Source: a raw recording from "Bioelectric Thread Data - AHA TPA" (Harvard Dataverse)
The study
Fibrin threads seeded with human iPSC-derived cardiomyocytes (WTC-GCaMP6f line) and 5% human cardiac fibroblasts are made to carry excitation between pieces of heart tissue. The collection was made to measure electrical and calcium-handling properties under different fabrication and maturation conditions.

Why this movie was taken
It is one of repeated, non-independent trials on one thread, unpaced or paced at 0.5-2 Hz; this one is paced at 0.5 Hz. Culture was RPMI/B27 (inferred from file names). Four panels show one field. Top: voltage-dye camera (di-4-ANEPPS), raw at left, -dF/F (0-2%) at right; motion and vibration dominate it, so it is not a reliable voltage readout. Bottom: GCaMP6f, raw at left, dF/F (0-29.6%) at right, brighter when calcium is higher. Channel identities are inferred. Change runs black-purple-orange-pale yellow against a running baseline (2 s top, 4 s bottom), lightly smoothed and damped in dim areas. 409 frames of 20 ms, each averaged from 1 ms frames, cover the whole 8.18 s; 60 µm per camera pixel, enlarged 2x. Trigger pulses: 0.29, 2.29, 4.29 and 6.29 s; pacing site logged as "top right". A stimulus does not imply a response. Motion is uncorrected, glow beside tissue may be scattered light, and use of a contraction blocker is not recorded.

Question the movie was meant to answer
Does calcium in the thread change during the recording, where and when, and how does any change relate in time to the stimuli?

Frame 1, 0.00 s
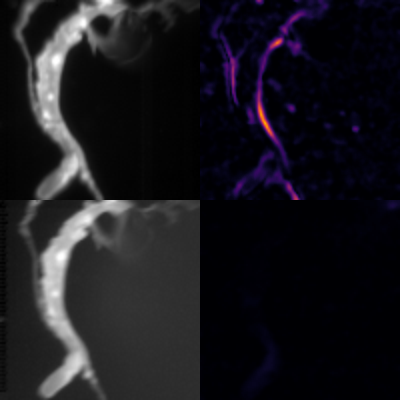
The tissue is a fibrin thread populated by human iPSC-derived cardiomyocytes, with a few cardiac fibroblasts that help remodel the matrix. It forms a thick, curved cable that splits at its lower end into a stubby branch and a thin strand, with a finer strand running alongside and looser material near the upper end. In cardiomyocytes generally, an action potential opens L-type calcium channels, and the entering calcium triggers further release from the sarcoplasmic reticulum through ryanodine receptors. Calcium then activates contraction until SERCA and the sodium-calcium exchanger clear it. Gap junctions pass depolarization between cells, so a continuous thread could relay a beat along its length. Pulses every 2 s will test whether this thread answers, but iPSC-derived cells can also beat spontaneously, so timing against each pulse matters.

The first pulse is still 0.29 s away, and cytosolic calcium is close to its baseline: GCaMP6f gives the whole cable a strong resting glow, yet its dF/F is almost zero. A very faint elevation in the lower cable and stubby branch could be the tail of an earlier transient or merely baseline drift. The voltage-dye signal hugs the tissue edges, as expected from slight movement or vibration, so it does not show depolarization.

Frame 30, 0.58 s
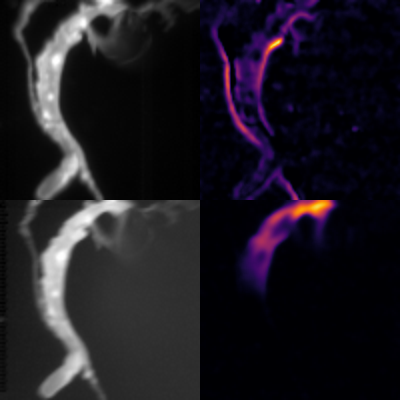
The thread's cardiomyocytes are responding with a travelling calcium rise, consistent with capture of the 0.29 s pulse. GCaMP6f stays at baseline at 0.28 s, then rises at the upper end by about 0.34 s, the end nearest the logged pacing site. By 0.58 s the rise has spread around the bend to about mid-cable, strongest where it began and fading toward its leading edge, while the lower cable and stubby branch remain quiet. If the field spans the logged 12 mm, the front moves at roughly 2.3 cm/s. That is far too fast for calcium diffusion, so it probably follows an action potential relayed through gap junctions, with each region releasing its own calcium. One response cannot exclude a coincidental spontaneous beat.

The faint lower-cable elevation faded before the pulse, which fits the tail of an earlier transient, though baseline drift remains possible. The voltage-dye edges flickered before the pulse too, so they add nothing. Inside the tissue, however, a broad signal steps up at the upper bend near 0.47 s and in mid-cable near 0.54 s, just ahead of local calcium. It could be the action potential, although local movement is not excluded.

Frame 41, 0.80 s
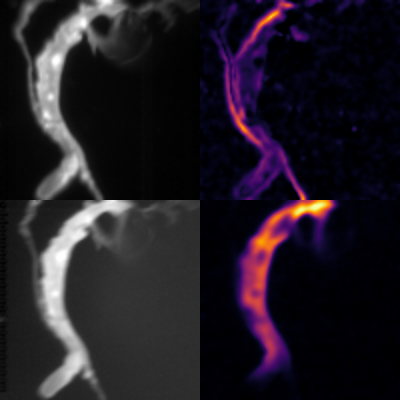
The thread's cardiomyocytes carry the beat down the rest of the main cable. By 0.80 s the GCaMP6f rise has reached the fork and is just entering the base of the stubby branch, about half a second after the pulse. Its front advances without an obvious stall at roughly 2.8 cm/s on the same 12 mm scale, slightly faster than around the bend, suggesting continuous electrical coupling to this point. Calcium keeps climbing behind the front, and even the first-activated upper end shows no clear decay, so entry and release still outweigh removal, although GCaMP6f's slow kinetics also delay the apparent peak.

Two small patches in mid-cable respond less than their surroundings. They coincide with bright spots in resting fluorescence, so they are probably dye-rich or autofluorescent clumps, or unresponsive cells, where a high baseline shrinks dF/F. The front passes around them unimpeded. The fine side strand shows no detectable rise, but damping in dim areas could hide one. The broad interior voltage-dye signal runs down the cable with the wave, stepping up in the lower cable near 0.70 s and at the fork near 0.73 s, some 20-40 ms before calcium there. That order fits depolarization, but contraction or focus change could contribute.

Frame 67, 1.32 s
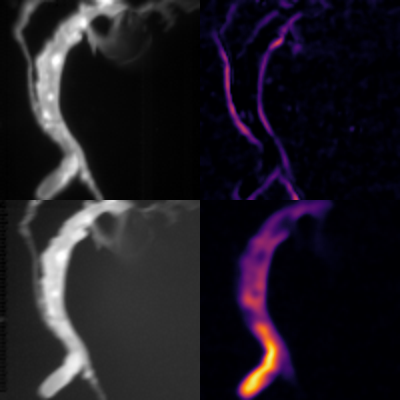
The cardiomyocytes of the stubby branch have joined the beat, while those at the upper end are already clearing their calcium. The GCaMP6f rise runs through the branch to its tip by about 0.88 s, so conduction passes the fork without an obvious delay. Calcium at the upper end levels off around 0.8-0.9 s and falls clearly by 1.06 s. Mid-cable peaks around 1 s and then fades, whereas the branch peaks near 1.15-1.25 s and is still high at 1.32 s.

Recovery therefore follows roughly the same order as activation, as expected if each region runs its own release-and-removal cycle. Removal is probably mainly SERCA refilling the stores, with sodium-calcium exchange exporting the rest, although sensor unbinding slows the apparent decay. The thin strand shows only a faint glow near the fork, possibly scattered light, so conduction into it is unproven.

The voltage-dye edges shift from one side of the cable to both, which fits movement but cannot time repolarization.

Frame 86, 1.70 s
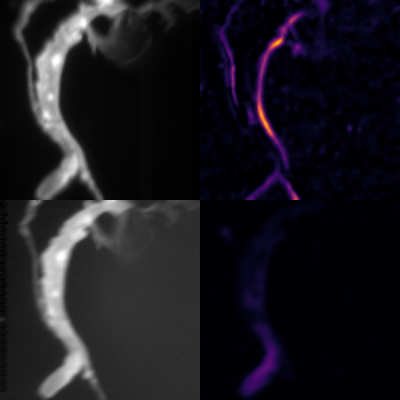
The cardiomyocytes are now clearing calcium along the whole thread, and no second wave interrupts the decline. GCaMP6f signal falls smoothly in the lower cable and stubby branch, roughly halving in about 0.2 s. By 1.70 s the upper cable is almost at baseline, while the fork and branch keep a modest elevation because they were activated late. The continuous fall suggests each region is finishing its own cycle, probably through SERCA uptake and sodium-calcium exchange, well before the 2.29 s pulse.

This residue has the same distribution as the faint signal at time zero, strengthening the idea that the earlier signal was the tail of a previous beat.

A faint spot appears near 1.54 s at the kink in the fine side strand and is still bright at 1.70 s. It climbs within about 0.15 s, more than a second after the pulse, while neighbouring strand stays dark and the strand sways no differently from before. A small, spontaneous calcium rise in a few cells there is therefore more likely than movement, and the main cable does not follow it. The voltage-dye edges swap sides repeatedly while calcium falls steadily, which fits vibration better than a single relaxation.

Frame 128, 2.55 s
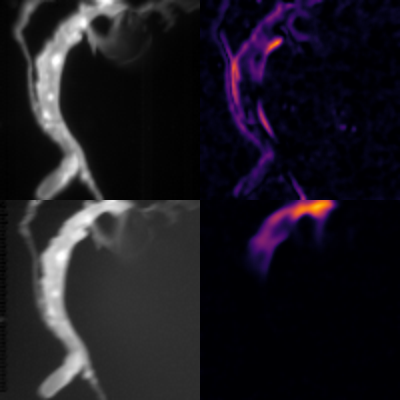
The thread's cardiomyocytes have finished one calcium cycle and begun another, which strengthens the case for capture. GCaMP6f decline continues without interruption, ending in the lower cable and stubby branch. The faint residue near 2.0 s resembles that at time zero, one pacing period earlier, supporting the tail of a previous beat at similar timing. The whole thread is at baseline by 2.27 s, so the cells have lowered cytosolic calcium before the 2.29 s pulse.

By 2.35 s the upper end is rising again, and by 2.55 s the front has passed the upper bend at roughly 2.3 cm/s while tissue beyond remains quiet. The matching origin, short delay and speed favour pacing over a coincidental spontaneous beat, though a spontaneous rhythm near 0.5 Hz is not excluded. Sodium channels have probably recovered and stores refilled enough for another full relay.

The side-strand spot peaks near 1.72 s and decays smoothly by about 2.2 s, a fast rise and slower fall like a calcium transient. It ends before the pulse, so the strand's kink is probably acting on its own.

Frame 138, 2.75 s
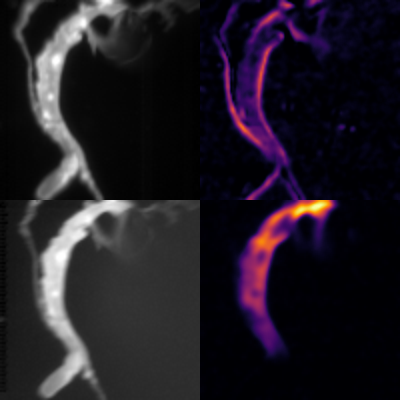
The cardiomyocytes are relaying the second beat down the main cable almost exactly as they did the first. The GCaMP6f front moves from just past the upper bend to the fork by 2.75 s, about 0.46 s after the pulse, at roughly 2.5-3 cm/s without stalling. The stubby branch is still quiet. This repeated timing strengthens the case for pacing and suggests that excitability recovered between beats.

Through the bend the concave side leads slightly, probably because its path is shorter, although uneven cell density or coupling could do the same. Calcium keeps building behind the front, but its rise at the upper end is slowing as release and removal approach balance.

The two weak mid-cable patches return in the same places, so they are fixed features of the tissue rather than chance local failures. The voltage-dye edges of the branch shift before its calcium rises, which fits vibration or passive pulling by contracting tissue upstream, not local contraction. Inside the cable, by contrast, the broad voltage-dye signal again steps up region by region, in mid-cable near 2.55 s and lower cable near 2.71 s, 20-40 ms ahead of calcium. Its tie to the wave makes an electrical contribution plausible.

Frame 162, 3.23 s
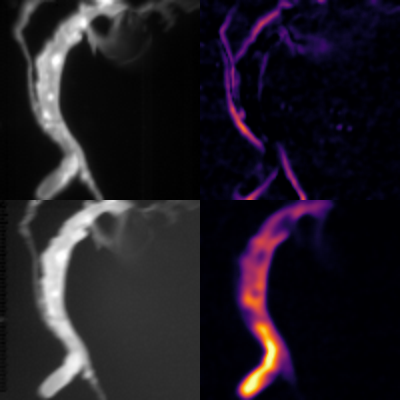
The stubby-branch cardiomyocytes have joined the second beat, while cells at the upper end are already clearing calcium. The GCaMP6f rise enters the branch base by 2.83 s and reaches its tip by 2.91 s. The upper end is falling by 3.07 s, mid-cable follows, and the branch is still near its peak at 3.23 s. These times nearly repeat those of the first beat relative to its pulse, so stable one-to-one pacing looks increasingly likely. Higher dF/F at the fork and branch may mean stronger local release or a lower resting signal.

The faint voltage-dye signal inside the tissue follows the front from cable into branch and has left the branch by about 3.15 s. At half height it lasts roughly 0.2-0.3 s, so it could reflect the relayed action potential, but contraction or focus change may travel the same way.

The thin strand again shows only a weak glow near the fork, leaving conduction there unproven.

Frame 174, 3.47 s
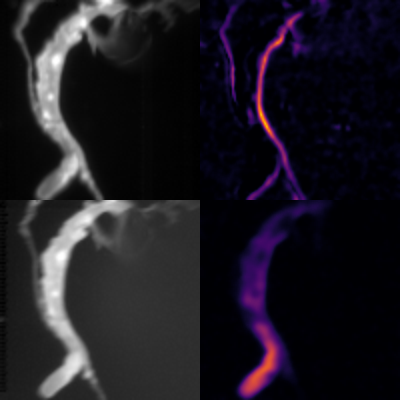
The cardiomyocytes have all entered the recovery phase of the second beat, with calcium removal now outpacing release even in the last-activated tissue. The stubby branch begins to dim by about 3.31-3.35 s, roughly 1 s after the pulse, and has lost a substantial part of its GCaMP6f rise by 3.47 s. Mid-cable roughly halves over the same interval and the upper end nears baseline, so the gradient left by conduction persists: cells activated first are furthest through recovery. The similar pace to the first beat suggests that uptake and export were not noticeably slowed by the preceding cycle. No new rise interrupts the decline.

The weak glow at the thin strand's base fades along with the fork, which favours scattered light without excluding a small response.

Between 3.35 and 3.47 s the voltage-dye signal switches from the cable's convex edge to its concave edge along nearly its whole length. Calcium falls smoothly meanwhile, so this is probably sideways movement of the thread, from vibration or relaxation, rather than repolarization.

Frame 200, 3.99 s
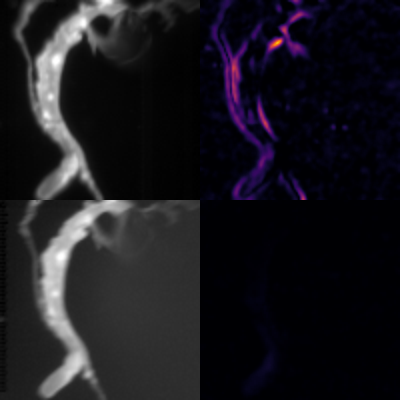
The cardiomyocytes have almost completed calcium removal for the second beat, returning the thread to a resting state about 0.3 s before the 4.29 s pulse. GCaMP6f signal falls fast at first, roughly halving every 0.15-0.2 s in the stubby branch, then tapers. This is what clearance does when pumps and exchangers work on a shrinking calcium load, probably mostly SERCA refilling the stores. By 3.99 s only a trace remains, strongest at the fork and branch base, which were activated late. It matches the residue seen at the same phase near 2.0 s and at time zero, so the cycle repeats with the pacing period, and no extra beat intrudes.

The voltage-dye edges keep swapping sides, with similar patterns returning about every 0.35 s as calcium approaches baseline. The side strand sways with the cable, so the whole preparation is probably vibrating. Faint signal also comes and goes inside the branch at this rhythm without a calcium rise, so voltage cannot be read there between beats. The cable's interior stays quieter, and its earlier stepwise signal is less affected by this doubt.

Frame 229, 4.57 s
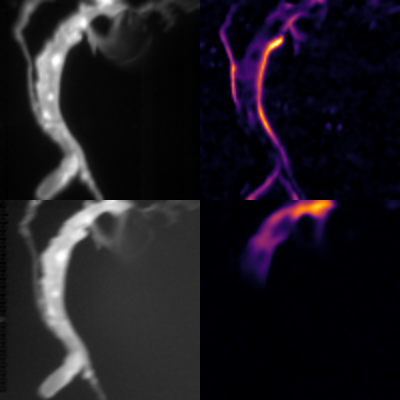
The cardiomyocytes clear the last of the second beat's calcium and launch a third, matching the earlier beats in timing and route. GCaMP6f is at baseline by 4.29 s; the upper end is rising by 4.35 s, about 50 ms after the pulse. By 4.57 s the front has rounded the bend toward mid-cable at roughly 2.3 cm/s, again leading on the concave side, while tissue beyond stays quiet. Three responses at nearly the same delay make one-to-one capture the best explanation, with no sign of worsening refractoriness or conduction.

The voltage-dye edges look alike at 4.19 and 4.57 s, but only the later time shows a broad interior signal, in the same upper-to-mid cable where calcium is rising. It appears within about 40 ms at each place and just before calcium there, a third time in the same order. That supports a beat-linked, probably electrical component, though local contraction could still add to it. GCaMP6f bleed-through is less likely, since brightening would have the opposite sign in -dF/F.

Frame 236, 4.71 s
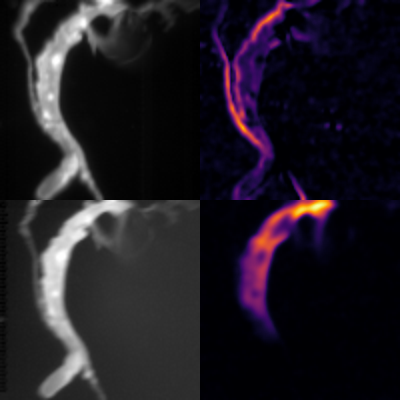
The cardiomyocytes of mid- and lower cable are joining the third beat, each region releasing its own calcium as excitation arrives. The GCaMP6f front travels from mid-cable into the lower cable, still short of the fork, by 4.71 s, 0.42 s after the pulse, at about 2.7 cm/s. It does not stall, and its timing is close to beat two, so coupling and excitability look stable from beat to beat. Calcium is still building behind the front, brightest at the upper end, while the stubby branch stays at baseline. The weak mid-cable patches return a third time.

The broad interior voltage-dye signal spreads downward too, filling mid-cable by about 4.57 s and stepping up in the lower cable by 4.71 s, only 20-40 ms ahead of calcium. That short lead is what a relayed action potential should give, since depolarization precedes calcium and the sensor lags. Weak signal already present in the branch at 4.65-4.71 s is different: it comes well before the wave and repeats an oscillation seen there between beats, so it is probably vibration.

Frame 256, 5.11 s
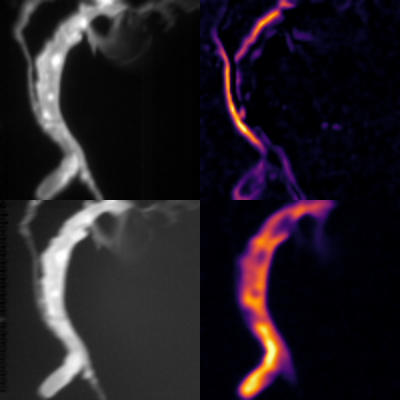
The stubby-branch cardiomyocytes have joined the third beat, completing the relay, and the upper end has switched from net calcium release to net removal. GCaMP6f signal rises at the fork by 4.77 s and extends through most of the branch by 4.85 s, about 0.56 s after the pulse. The upper end weakens slightly by 4.97 s and clearly by 5.05 s, while fork and branch are still climbing or near peak at 5.11 s. This timing closely repeats beats one and two, adding support for stable one-to-one pacing. Because each transient outlasts the conduction delay, the whole cable is elevated at once.

The fork again rises steeply and overtakes mid-cable, so its larger dF/F is a reproducible local property: stronger release, or lower resting signal.

The interior voltage-dye signal leaves mid-cable by about 5.05 s, while calcium there remains high, and lingers faintly in the branch. That order fits repolarization, but movement still prevents a firm reading. The thin strand's basal glow again tracks the fork.

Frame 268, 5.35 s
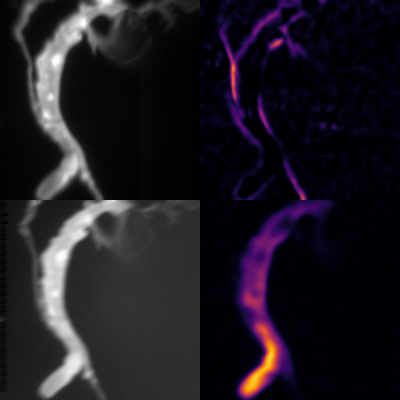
The cardiomyocytes have moved from release into recovery along the whole thread, so calcium removal now dominates even in the last-activated tissue. GCaMP6f signal roughly halves in the upper and mid-cable over this quarter second, while the fork and stubby branch hold near their peak until about 5.23 s and then dim. The tissue just above the fork, brightest at 5.11 s, falls first, leaving the fork and branch base brightest by 5.35 s. Over this short distance recovery does not simply follow activation: the branch tip, activated last, falls as early as the fork and faster than the branch base, so its transient is shorter. The branch turns over about 1 s after the pulse, close to beats one and two, which argues against calcium handling slowing from beat to beat.

The faint interior voltage-dye signal leaves the branch by 5.23 s, well before calcium there falls much, which fits repolarization, although movement remains an alternative. Edge signal returns to the cable's concave side from about 5.19 s after staying on the convex side since soon after mid-cable activated. The same stay occurred in both earlier beats at nearly the same phase, so it probably records contraction and relaxation, with vibration shifting the exact moment.

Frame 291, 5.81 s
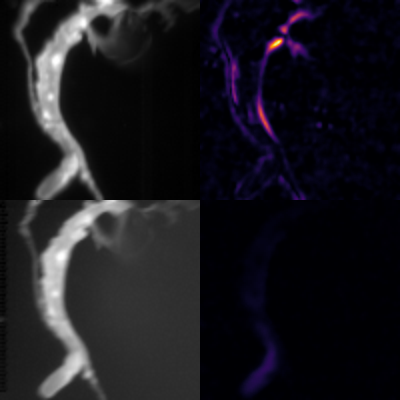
The thread's cardiomyocytes are clearing the third beat's calcium, and the fall is smooth everywhere. GCaMP6f signal in the fork and stubby branch roughly halves every 0.15-0.2 s, while the upper cable, already low at 5.35 s, slows as it nears baseline. By 5.81 s, 1.52 s after the pulse, only a weak elevation remains, strongest at the fork and branch base and already lower at the branch tip. This matches the clearance pace of the earlier beats, so removal, probably led by SERCA, appears to keep up at this rate. No secondary rise appears in the cable or branch, giving no sign of the spontaneous release that overloaded stores can produce in cardiomyocytes, though small or single-cell events could be missed at this scale.

The voltage-dye edges switch sides during this steady decline, and signal briefly fills part of the branch around 5.73 s without any calcium rise. Movement can therefore mimic the interior signal in the branch, so any repolarization reading is weaker there.

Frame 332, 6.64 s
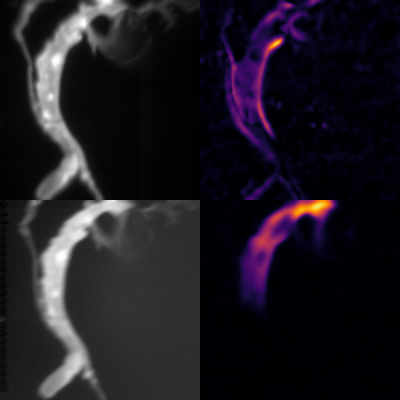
The cardiomyocytes finish clearing the third beat and start a fourth, so all four pulses have now been followed by the same response. GCaMP6f residue drains last from the fork and branch and is gone by 6.22 s. The upper end begins to rise by 6.36 s, within 70 ms of the 6.29 s pulse. The front rounds the upper bend by 6.50 s and reaches mid-cable by 6.64 s at roughly 2.3 cm/s, matching earlier beats, so one-to-one capture with stable coupling is now well supported. The upper weak patch is again bypassed.

The spot returns at the side strand's kink near 5.95 s, peaks near 6.15 s and fades over the next 0.4 s. It starts before the pulse and at a different phase from its first appearance, and the strand is unusually still at this time. The few cells there are therefore probably having a second spontaneous calcium transient, which neither comes from the main cable nor spreads into it.

Broad interior voltage-dye signal again joins the calcium rise in the upper and mid-cable. Vibration is now at its weakest, so the step stands out clearly from a quiet baseline, which favours a beat-linked electrical component.

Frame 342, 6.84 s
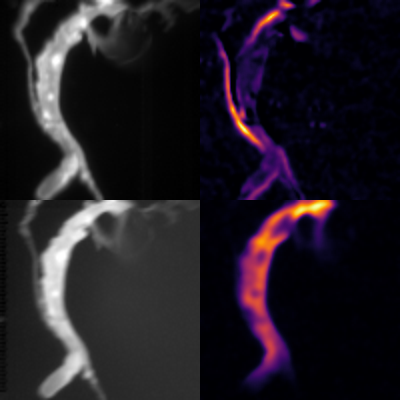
The cardiomyocytes carry the fourth beat down the main cable and into the base of the stubby branch. The GCaMP6f front leaves mid-cable at 6.64 s, reaches the fork by about 6.78 s and is entering the branch by 6.84 s, 0.55 s after the pulse. Its speed is just under 3 cm/s without a stall, within the spread of the earlier beats, so coupling and excitability show no sign of fatigue. Lower-cable calcium climbs steeply within about 60 ms of the front's passage, while the upper end is barely rising, close to balance between release and removal. Both weak mid-cable patches return for a fourth time.

A limb of the loose tissue below the upper end also glows faintly, as it has in every beat. Its rise lags the adjoining upper end by roughly 0.1 s, which hints at a few coupled cells activated in turn, although scattered light from the cable may contribute.

Broad interior voltage-dye signal reaches the fork by about 6.76 s and the branch base near 6.78 s, 20-40 ms ahead of calcium at each place. With less vibration than in earlier beats, this ordered step is better evidence for a travelling depolarization, though contraction cannot be removed from the signal.

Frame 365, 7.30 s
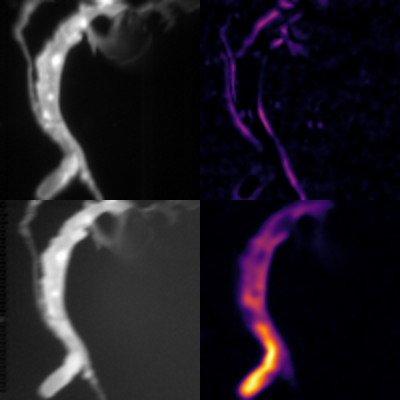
The stubby-branch cardiomyocytes complete the fourth relay, while those at the upper end have moved from net calcium release to net removal. The GCaMP6f rise reaches the branch tip by 6.92 s, about 0.63 s after the pulse. The upper end weakens by 7.06 s and is low by 7.30 s, with mid-cable following. The branch turns over last: its signal builds until about 7.14-7.22 s and remains high at 7.30 s, 1.01 s after the pulse. Activation and recovery have kept nearly the same timing through four beats, so the cells probably reload their stores adequately at 0.5 Hz.

Interior voltage-dye signal fades from mid-cable by about 7.06 s and from the branch by 7.22 s, before branch calcium falls. However, the fork loses it near 7.00 s, so this is not a clean repolarization sequence. Concave-edge signal returns along the cable by 7.22 s, close to its phase in beat three. That weakens the earlier preference for vibration over beat-locked relaxation.

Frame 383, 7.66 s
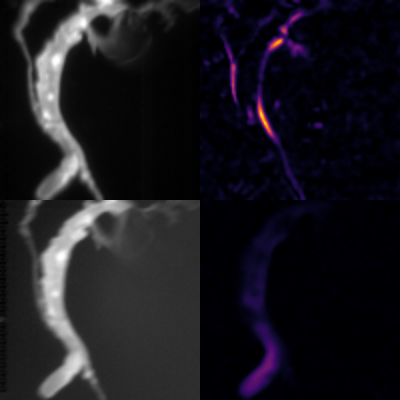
The cardiomyocytes are in the removal phase of the fourth beat along the whole thread, now including the stubby branch. The branch and fork, still near peak at 7.30 s, dim from the next moments onward and roughly halve every 0.15-0.2 s, while the upper cable is almost at baseline by 7.66 s, 1.37 s after the pulse. This matches earlier beats, so clearance, probably led by SERCA, shows no slowing over four cycles. No further pulse falls within the recording, so any new rise before it ends would be unpaced; none has begun.

The weak mid-cable patches lose contrast as their surroundings recover, and the loose tissue's glow fades with the cable, so neither shows independent calcium activity.

The voltage-dye edge signal moves largely to the convex side by about 7.42 s and back to the concave side by 7.60 s during this smooth fall. This is a small swing, probably vibration. It differs from the larger convex-side stay during high calcium, which has come at nearly the same phase of all four beats and is better explained by contraction.

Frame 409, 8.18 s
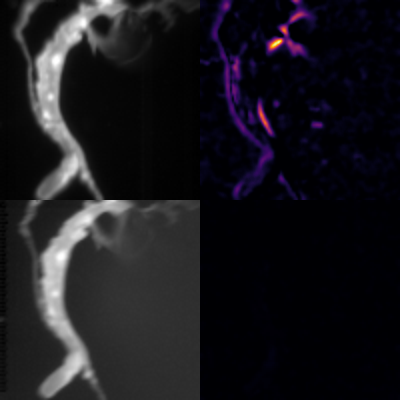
The cardiomyocytes finish clearing the fourth beat's calcium and the thread returns to rest. GCaMP6f signal drains last from the fork and stubby branch. A trace remains at 8.00 s, the same phase as the residue at time zero, and it is essentially gone by 8.18 s, 1.89 s after the pulse. No unpaced rise appears, but the recording stops before another pulse would be due at 2 s spacing, so the last note's test for spontaneous beating is weak.

The movie therefore shows four calcium waves for four pulses, each starting at the upper end within about 0.1 s and reaching the branch tip about 0.6 s after its pulse. This is best explained by one-to-one capture and gap-junctional relay, although this recording alone cannot formally exclude a matching spontaneous rhythm. Conduction into the thin strand remains unproven, and the side strand's kink stays quiet here after its two separate transients.

The voltage-dye edge signal stays mainly on the cable's concave side until about 8.0 s, then weakens by 8.18 s as faint signal returns in the branch with calcium at rest. Vibration is weaker than in the first beats but persists at the end.

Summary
Cardiomyocytes in the fibrin thread relay a beat from the upper end to the stubby branch, each region running its own calcium cycle. GCaMP6f shows four waves, following pulses at 0.29, 2.29, 4.29 and 6.29 s. Each starts at the upper end within about 0.05 s, enters the branch after about 0.5 s and rises at its tip by about 0.6 s. The speed is roughly 2.6 cm/s if the field spans the logged 12 mm, or half that if 60 µm refers to an unenlarged camera pixel. Either is too fast for calcium diffusion, so the wave probably follows action potentials passed through gap junctions, with L-type entry and ryanodine-receptor release raising calcium locally. Recovery broadly follows activation: the upper end falls from about 0.6 s after each pulse and the branch after about 1 s. Calcium then roughly halves every 0.15-0.2 s, probably mainly through SERCA, and nears baseline before the next pulse. Timing barely changes over four beats, giving no sign of fatigue. Vibration near 2.8 Hz and probable beat-locked contraction dominate the voltage-dye edges.

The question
The movie answers this clearly for the main cable and stubby branch. Calcium rises four times, once after each pulse, always from the upper end nearest the logged pacing site. At 2.55 s and 4.57 s, about 0.27 s after their pulses, the front has rounded the upper bend in nearly the same position. At 5.81 s calcium is draining, last from the fork and branch base; at 8.18 s the thread is at rest. One-to-one capture is the best explanation. Two unpaced recordings of what appears to be the same thread strengthen it: each shows a single beat in 8.18 s, starting in the mid to lower cable and spreading both ways, while another 0.5 Hz trial repeats the four waves. The side strand's kink has two separate faint transients, near 1.5-2.2 s and 5.95-6.5 s, unrelated to the pulses and probably spontaneous. Activity in the thin strand is unresolved, and action-potential duration is not established.

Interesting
1. The fork and branch reach higher dF/F than mid-cable on every beat, and the branch tip has the shortest transient, about 0.55 s at half height against roughly 0.7 s upstream. Local release, removal or resting fluorescence may differ. The pattern is reliable, its cause uncertain. Ratiometric calcium imaging and cardiomyocyte counts there would separate these.

2. The wave passes two weak mid-cable patches and the fork without visible delay. This suggests enough coupled tissue to bypass local gaps and supply the branch. I am fairly confident at this resolution, though hidden tissue depth could carry the bypass. The margin has a limit: in a companion 1.8 Hz recording the thread follows only alternate pulses for about the first 5 s. Stepwise pacing rates and connexin-43 staining would locate the weak link.

3. Inside the cable, the voltage-dye signal steps up within about 40 ms and leads local calcium by 20-40 ms, in the same order on all four beats. The action potential is the likeliest source, with moderate confidence: the step is clear even when vibration is weakest, but branch signal also appears while calcium is at rest, and its slow return may include contraction. Ratiometric voltage imaging with a contraction blocker and a damped stage would decide.

